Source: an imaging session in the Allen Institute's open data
# Inhibitory neurons in visual cortex quieten when a running mouse stops to drink

This mouse watched flashing pictures at a run. It eased off slightly at each flash, and when the picture changed it braked to a halt and licked for water. The inhibitory neurons of its primary visual cortex answered the change with a burst, just ahead of the braking. Then, starting before the first lick, 83% of them dropped below their earlier level, and the population's calcium signal above baseline halved within about a second. Stops with no lick, nearly all late in the session, took several seconds of stillness to do the same.

After 36 minutes the mouse largely gave up the task, although it often kept running. That accident helps separate what these cells owe to the screen from what they owe to the animal. The burst survived on the changes that the mouse ignored, and the lull did not. Beneath both lay a division of labour by depth: most cells near the surface became active when pictures were absent, while deeper cells more often followed the flashes.

## The cells and the experiment

Cortex has several families of inhibitory neuron. Parvalbumin (PV) cells inhibit the cell bodies of excitatory neurons, and somatostatin (SST) cells inhibit their dendrites. VIP cells mainly inhibit SST cells and so can release excitatory neurons from inhibition. Further types populate layer 1, just under the surface. In this six-month-old male, inhibitory neurons of all families made the calcium indicator jGCaMP8s. The recording therefore shows them working side by side, but cannot say which family a cell belongs to.

The mouse was head-fixed on a running disc. Two-photon imaging followed 423 usable cell bodies about 11 times a second, in eight planes from 40 to 302 µm deep, under a patch of cortex 400 µm wide. Activity is given as fractional fluorescence change above baseline (ΔF/F), or in units of each cell's own standard deviation (SD).

For an hour, one of eight natural pictures appeared for 0.25 s every 0.75 s, with grey in between. The picture repeated until it changed, and a lick 0.15–0.75 s after a change earned water. Occasionally a flash was omitted. Five minutes of blank grey came before and after. In the protocol, this session introduces a new set of pictures to a trained mouse. The mouse reported 124 of 154 changes (81%) in the first 36 minutes, and 17 of 131 (13%) afterwards.

## Shallow cells fill the gaps and deeper cells follow the flashes

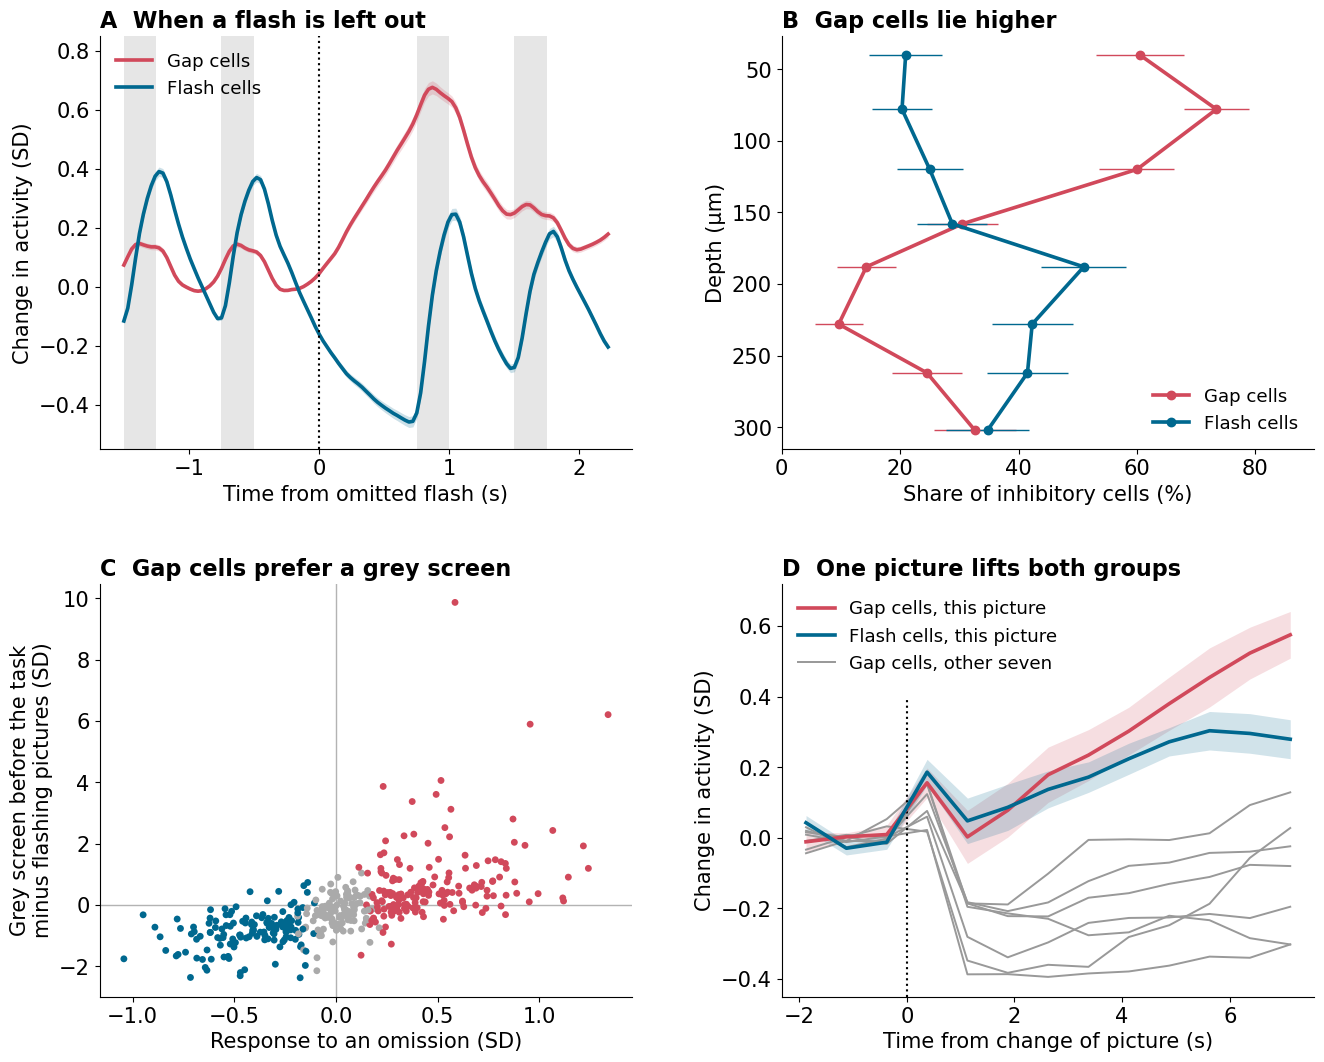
*Figure 1. Two kinds of inhibitory response. Grey bars in A mark flashes. Each dot in C is a cell, coloured as in A. D follows activity as a picture repeats, with the gap cells' favourite picture in colour. Bands and error bars in all figures are standard errors.*

An omitted flash pulled the population apart (Figure 1A). In 171 cells (40%), called gap cells here, activity climbed steadily, departed from its usual course about 0.2 s after the flash was due, and peaked just after the next picture arrived. In 144 cells (34%), called flash cells, activity pulsed with every picture and sank when none came. The two groups are the ends of a continuum, but a cell's place on it was stable: responses to alternate omissions correlated at 0.95 across cells.

Depth predicted that place (Figure 1B). Gap cells made up 65% of the cells at 40–120 µm and 21% of those at 188–302 µm. Flash cells went the other way, from 21% to 45%. The crossover lay near 160 µm. The trend was not uniform, since gap cells were rarest at 228 µm (about 10%) and recovered to a third in the deepest plane.

Running does not explain the climb. Late in the session it measured 0.48 SD while the mouse ran and 0.45 SD while it stood still. Nor was it stray light from the surrounding mesh of fibres, which brightened only about a sixth as much as the gap cells did.

The gradient probably reflects a changing mixture of families. VIP cells are concentrated in the upper layers and are known to ramp up during omissions in this task (Garrett et al., 2020, eLife). Flash cells would then be mostly PV and SST cells, driven by nearby excitatory neurons. These identities are guesses, and the shallowest gap cells may well include layer 1 types.

One result sits awkwardly with the earlier work, in which VIP cells ramped with familiar pictures but did little during omissions of new ones. Here the pictures were nominally new, yet the climb was already 0.37 SD in the first ten minutes, against 0.40–0.52 SD in later stretches. Many gap cells may not be VIP cells, novelty may have had little hold on them, or the mouse may have seen these pictures before. One session cannot decide.

## Gap cells need no surprise to climb

A response to a missing picture looks like a violated expectation. Two observations show that these cells also rise when nothing unexpected happens.

First, gap cells needed no rhythm to be broken. In the last minutes before the day's first flash, 74% of them were more active on the blank screen than they would be during the opening minutes of the task, comparing only periods of running. Just 6% of flash cells were. Across all cells, this preference for grey predicted the omission response with a rank correlation of 0.76 (Figure 1C). The blank period after the task gave 0.83.

Second, one picture raised them while it repeated perfectly on schedule. Under it, gap cells climbed by 0.51 SD over about six seconds. The other seven pictures moved them by between −0.31 and +0.08 SD (Figure 1D). For 92 of the 171 gap cells, this one picture produced the highest sustained activity. Their preference for it held whether the mouse was working, running idly or standing still. It was also the picture the working mouse reported least, on 12 of 21 changes against 84% for the rest, although that comparison rests on few trials.

This picture did not simply act as a blank. It evoked the smallest pulses in flash cells, 0.20 SD against 0.26–0.40 SD for the others. Yet their average activity rose under it too, by 0.29 SD, whereas a grey screen lowered it. Across the eight pictures, the sustained levels of the two groups tended to go up and down together.

One candidate mechanism for the climb in a gap is release from inhibition. Each flash would recruit cells that briefly suppress the gap cells, which recover when no flash comes. This fits the finding that VIP cells prefer low contrast and that SST cells have the complementary tuning (Millman et al., 2020, eLife). It also fits electrical recordings in this task, in which visual cortical firing ramps straight through an omission with no distinct event at the expected time (Nitzan and Buzsáki, 2025, Science Advances). But the average activity of flash cells cannot be what sets the gap cells' level, and an added contribution from expectation is not excluded.

## Depth matters more than sideways distance

Inhibitory cells fluctuated together across the whole patch. With the average effects of pictures and running removed, pairs in the same plane correlated at 0.26 when 20–50 µm apart, and still at about 0.23 when more than 250 µm apart. Pairs separated by 200 µm or more in depth correlated at 0.17. Similarity of picture preferences followed the same pattern more sharply. It fell from 0.27 to 0.22 sideways, but from 0.23 within a plane to 0.10 across that span of depth.

Gap cells were the most tightly bound, correlating at 0.31 with one another, against 0.17 among flash cells. Gap cells and flash cells correlated positively, at 0.16 overall, though at only about 0.05 while the working mouse ran. So their opposition is a response to the screen, and their spontaneous fluctuations show no seesaw. What they share may reflect swings of arousal, along with some stray light from surrounding fibres.

Running also had a preferred depth. Overall, 66% of cells were reliably more active during running than at rest, and 13% were less active. At 188–228 µm, 88 of 100 cells preferred running and none preferred rest. In the top three planes the shares were 54% and 15%.

Other work shows that running excites VIP, SST and PV cells alike during visual stimulation (Pakan et al., 2016, eLife), and that the effect of brain state differs among molecular subtypes (Bugeon et al., 2022, Nature). Widespread inputs acting on a layered mixture of cell types would produce the pattern seen here.

## A few dozen broadly tuned cells identify the picture

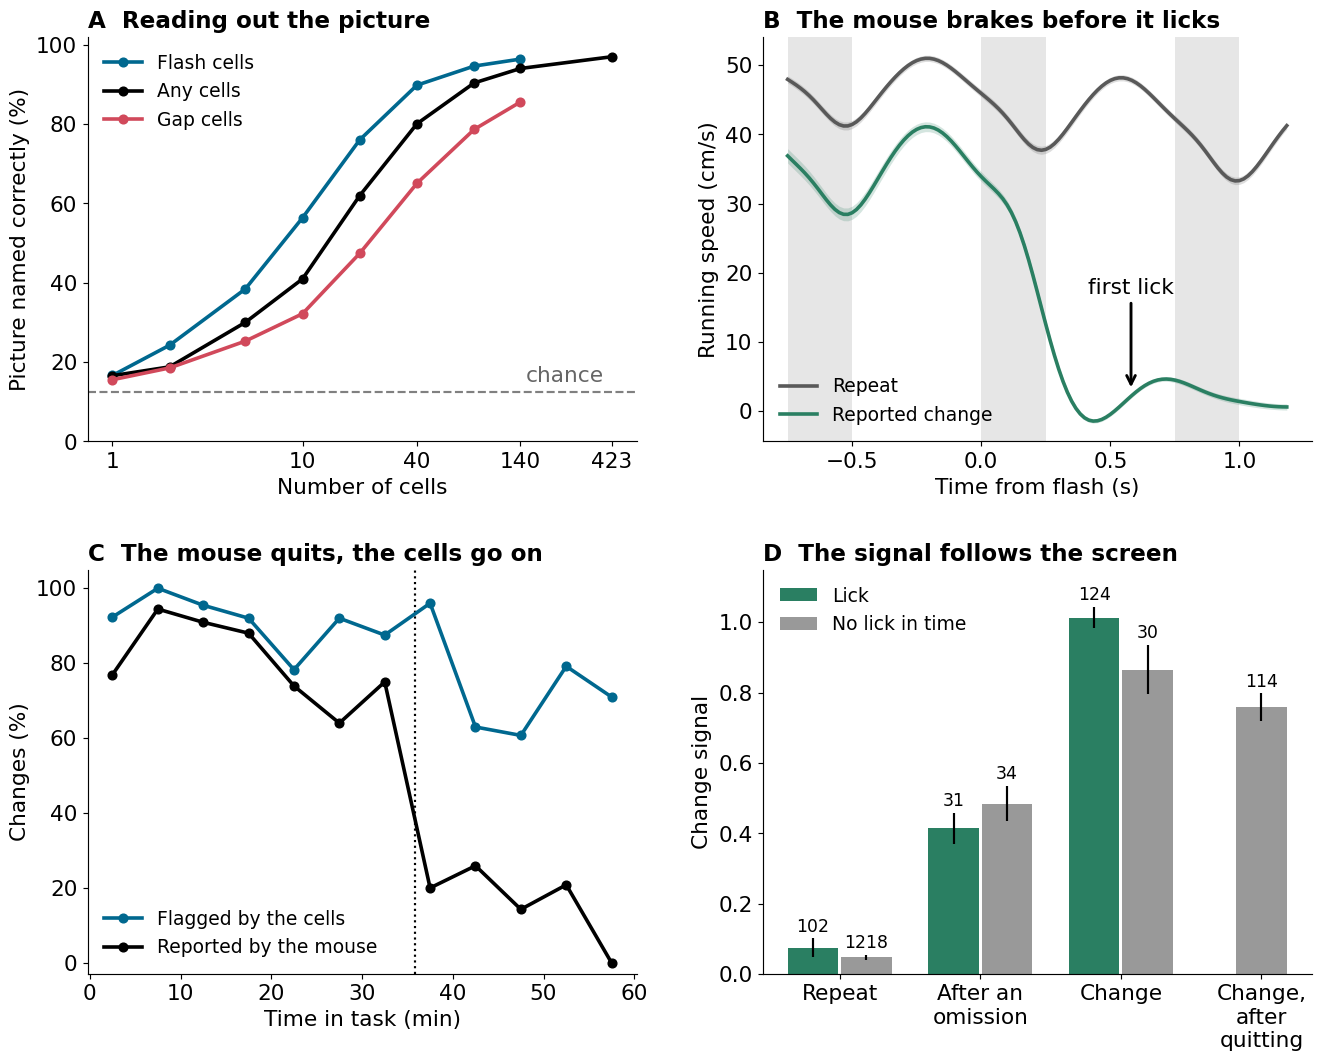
*Figure 2. What the cells signal and what the mouse does. Grey bars in B mark flashes. The dotted line in C marks quitting. Numbers in D count flashes, and the first three pairs of bars come from before the mouse quit.*

Single cells were unselective in one sense: 97 of the 144 flash cells responded to all eight pictures. But the level of activity depended on the picture in 96% of all cells, and these modest differences added up. On flashes it had not been trained on, a linear readout named the picture 41% of the time from 10 random cells, 80% from 40 and 97% from all 423. Chance was 12.5% (Figure 2A). Forty flash cells reached 90%, and forty gap cells 65%. A readout trained while the mouse worked was still 95% correct after it quit.

The inhibitory population therefore carries the picture's identity. Much of it lay in levels that persisted from one repeat to the next, since the rise at each flash alone gave 37% from 40 cells and 84% from all. Probably each inhibitory cell pools many excitatory neighbours, with enough bias in its sample to leave a signature.

## The change signal precedes the brake and outlasts the mouse's interest

A changed picture evoked about twice the response of a repeat, and 78% of cells showed a reliable increase. Telling a change from a repeat can be scored from 0.5 (guessing) to 1 (perfect). Using the first 0.23 s of the response over the whole session, 20 random cells scored 0.81, 80 cells 0.90 and the whole population 0.96.

The first measured sign of the mouse's decision was in its legs (Figure 2B). While it worked, its speed swung by 12 cm/s with every flash, around a mean of 45 cm/s. After it quit, the swing shrank to 5 cm/s at the same mean speed. Reported changes began from a slower run, about 35 cm/s. Speed had then halved by 0.20 s, whereas the first lick came at 0.58 s. Of 30 changes counted as misses during the working period, 18 drew a lick that came too late.

The cells led the legs, though narrowly. In the working mouse, by 0.15 s they separated changes from repeats with a score of 0.96, when running speed scored only 0.65. The signal did not depend on braking. A readout built only from late flashes, with no brake or lick, scored 0.95 on the working period.

Quitting left the size of the burst intact. Changes and repeats evoked 0.39 and 0.21 SD while the mouse worked, and 0.42 and 0.19 SD afterwards. The cells still flagged 72% of the 114 changes that the mouse ignored late in the session, while wrongly flagging 4% of repeats (Figure 2C). The early pattern did weaken somewhat. On a scale where repeats sit near 0 and reported changes near 1, late ignored changes reached 0.76. Disengagement, rest and slow drift of the focus could each account for part of that loss.

Adaptation is the probable source of the signal: repetition weakens the inputs that carry one picture, and a different picture arrives through fresh ones. The mouse evidently did not quit because its visual cortex had stopped registering changes.

## Mistaken licks carry no false change signal

If the mouse licked at repeats because its visual cortex mistook them for changes, those repeats should look like changes. They did not (Figure 2D). The change signal was 0.08 on 102 repeats that drew a lick and 0.05 on 1,218 that did not, a difference within the noise.

Omissions were a stronger temptation. The working mouse licked at 48% of the flashes that followed an omission, against 8% of ordinary repeats. These flashes did partly resemble changes, as expected if adaptation fades during a longer pause. But the signal was no larger when the mouse licked (0.41) than when it held back (0.48). The height of the gap cells' climb did not predict the lick either. Only on true changes was there a hint of a link to choice, with 1.01 on reported changes and 0.87 on misses.

Activity just before a repeat predicted a mistaken lick weakly, with a score of 0.66. It added nothing to a prediction from running speed, recent licking and context, which scored 0.71. The cells became clearly informative (0.85) only 0.23–0.42 s after the flash, when the mouse was typically already braking. These errors may arise elsewhere, in circuits that time or release the action, although unrecorded excitatory neurons might tell a different story.

## Stopping to drink brings a fast, broad lull

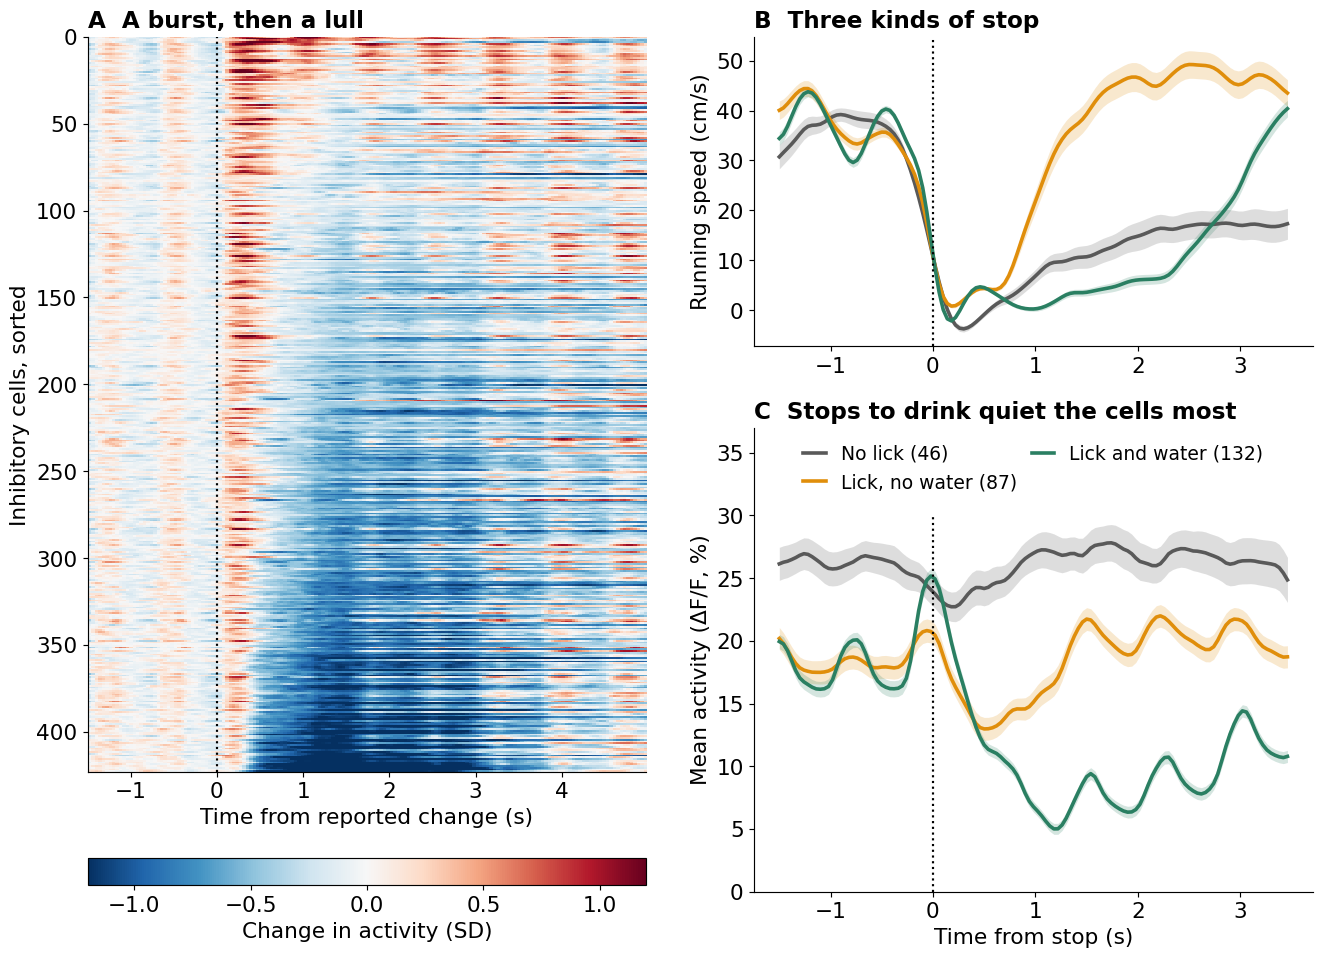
*Figure 3. The lull. Each row in A is a cell, averaged over reported changes. B and C compare stops from similar speeds, with the number of stops in brackets. Stops without a lick came almost entirely after the mouse had quit.*

When the running mouse reported a change, 352 of the 423 cells fell below their earlier level during the next flash cycle, and only 26 rose (Figure 3A). Mean ΔF/F dropped from 18% to 8%. The lull took in 95% of gap cells, 71% of flash cells and at least 70% of the cells in every plane. Flash cells answered the next picture with about a third of their usual estimated firing. One flash later their pulses had largely recovered, although overall activity was still low.

Activity diverged from that on ignored changes at about 0.45 s, just before the typical lick and the water. It was lowest near 1.5 s and had half recovered by 3.5 s, as the mouse ran off again. When the mouse ran straight through a change, there was no lull.

The obvious explanation is that running excites these cells and the running had stopped. Ordinary stillness did lower activity as much, but more slowly. Over roughly the first second, 132 rewarded stops lowered the population signal by 48% (Figure 3B, C). The 87 stops with an unrewarded lick, which were much briefer, lowered it by 21%. The 46 stops without a lick, from the same speed but from higher activity, left it down by just 2% after a short dip (95% interval, 11% down to 6% up). On 15 lickless stops that lasted, mean ΔF/F slid from 27% to 12% only by the fifth second. The lull also reached further than rest did: of the 54 cells that normally preferred rest, 36 joined it.

Water was not needed. On the 18 changes that drew a lick too late, the mouse stopped and got nothing, yet the signal fell by 42%. Nor did water seem sufficient, since 13 rewards earned from a standstill, at a lower starting level, brought no fall.

Engagement may matter more than the lick. Among unrewarded lick stops that lasted about a second or more, 14 in the working period lowered the signal by 39%. The 15 after quitting lowered it by only 8%, much like the lickless stops of the same period, although four late rewarded stops still brought the lull. These samples are small, and licking, engagement and time in the session cannot be fully separated.

A shift of the brain during braking is an unlikely cause. Cells that brightened as the focus drifted over the hour and cells that dimmed should react oppositely to such a shift, yet about 90% of each kind fell.

A reasonable guess is that a movement-related drive, perhaps carried by acetylcholine or by feedback from motor areas, shuts off abruptly when the mouse halts in expectation of water. After an ordinary stop it may linger, or be sustained by fidgeting that the wheel does not register. The result contrasts with a report that reward activates most VIP cells across the cortex during early learning of an auditory task (Szadai et al., 2022, eLife). In this practised runner, any such activation was outweighed in all but 4 of the 171 gap cells.

## What remains open

All of this comes from one session in one mouse, without pupil measurements or cell-type labels. Excitatory neurons were not recorded, so the lull could mean either that they are released from inhibition or that the whole local circuit falls quiet. What the session does show is that the same inhibitory cells carry two messages in quick succession. For the first quarter of a second after a change they mostly describe the screen, whatever the mouse goes on to do. From about half a second on, their overall level is dominated by what it did.

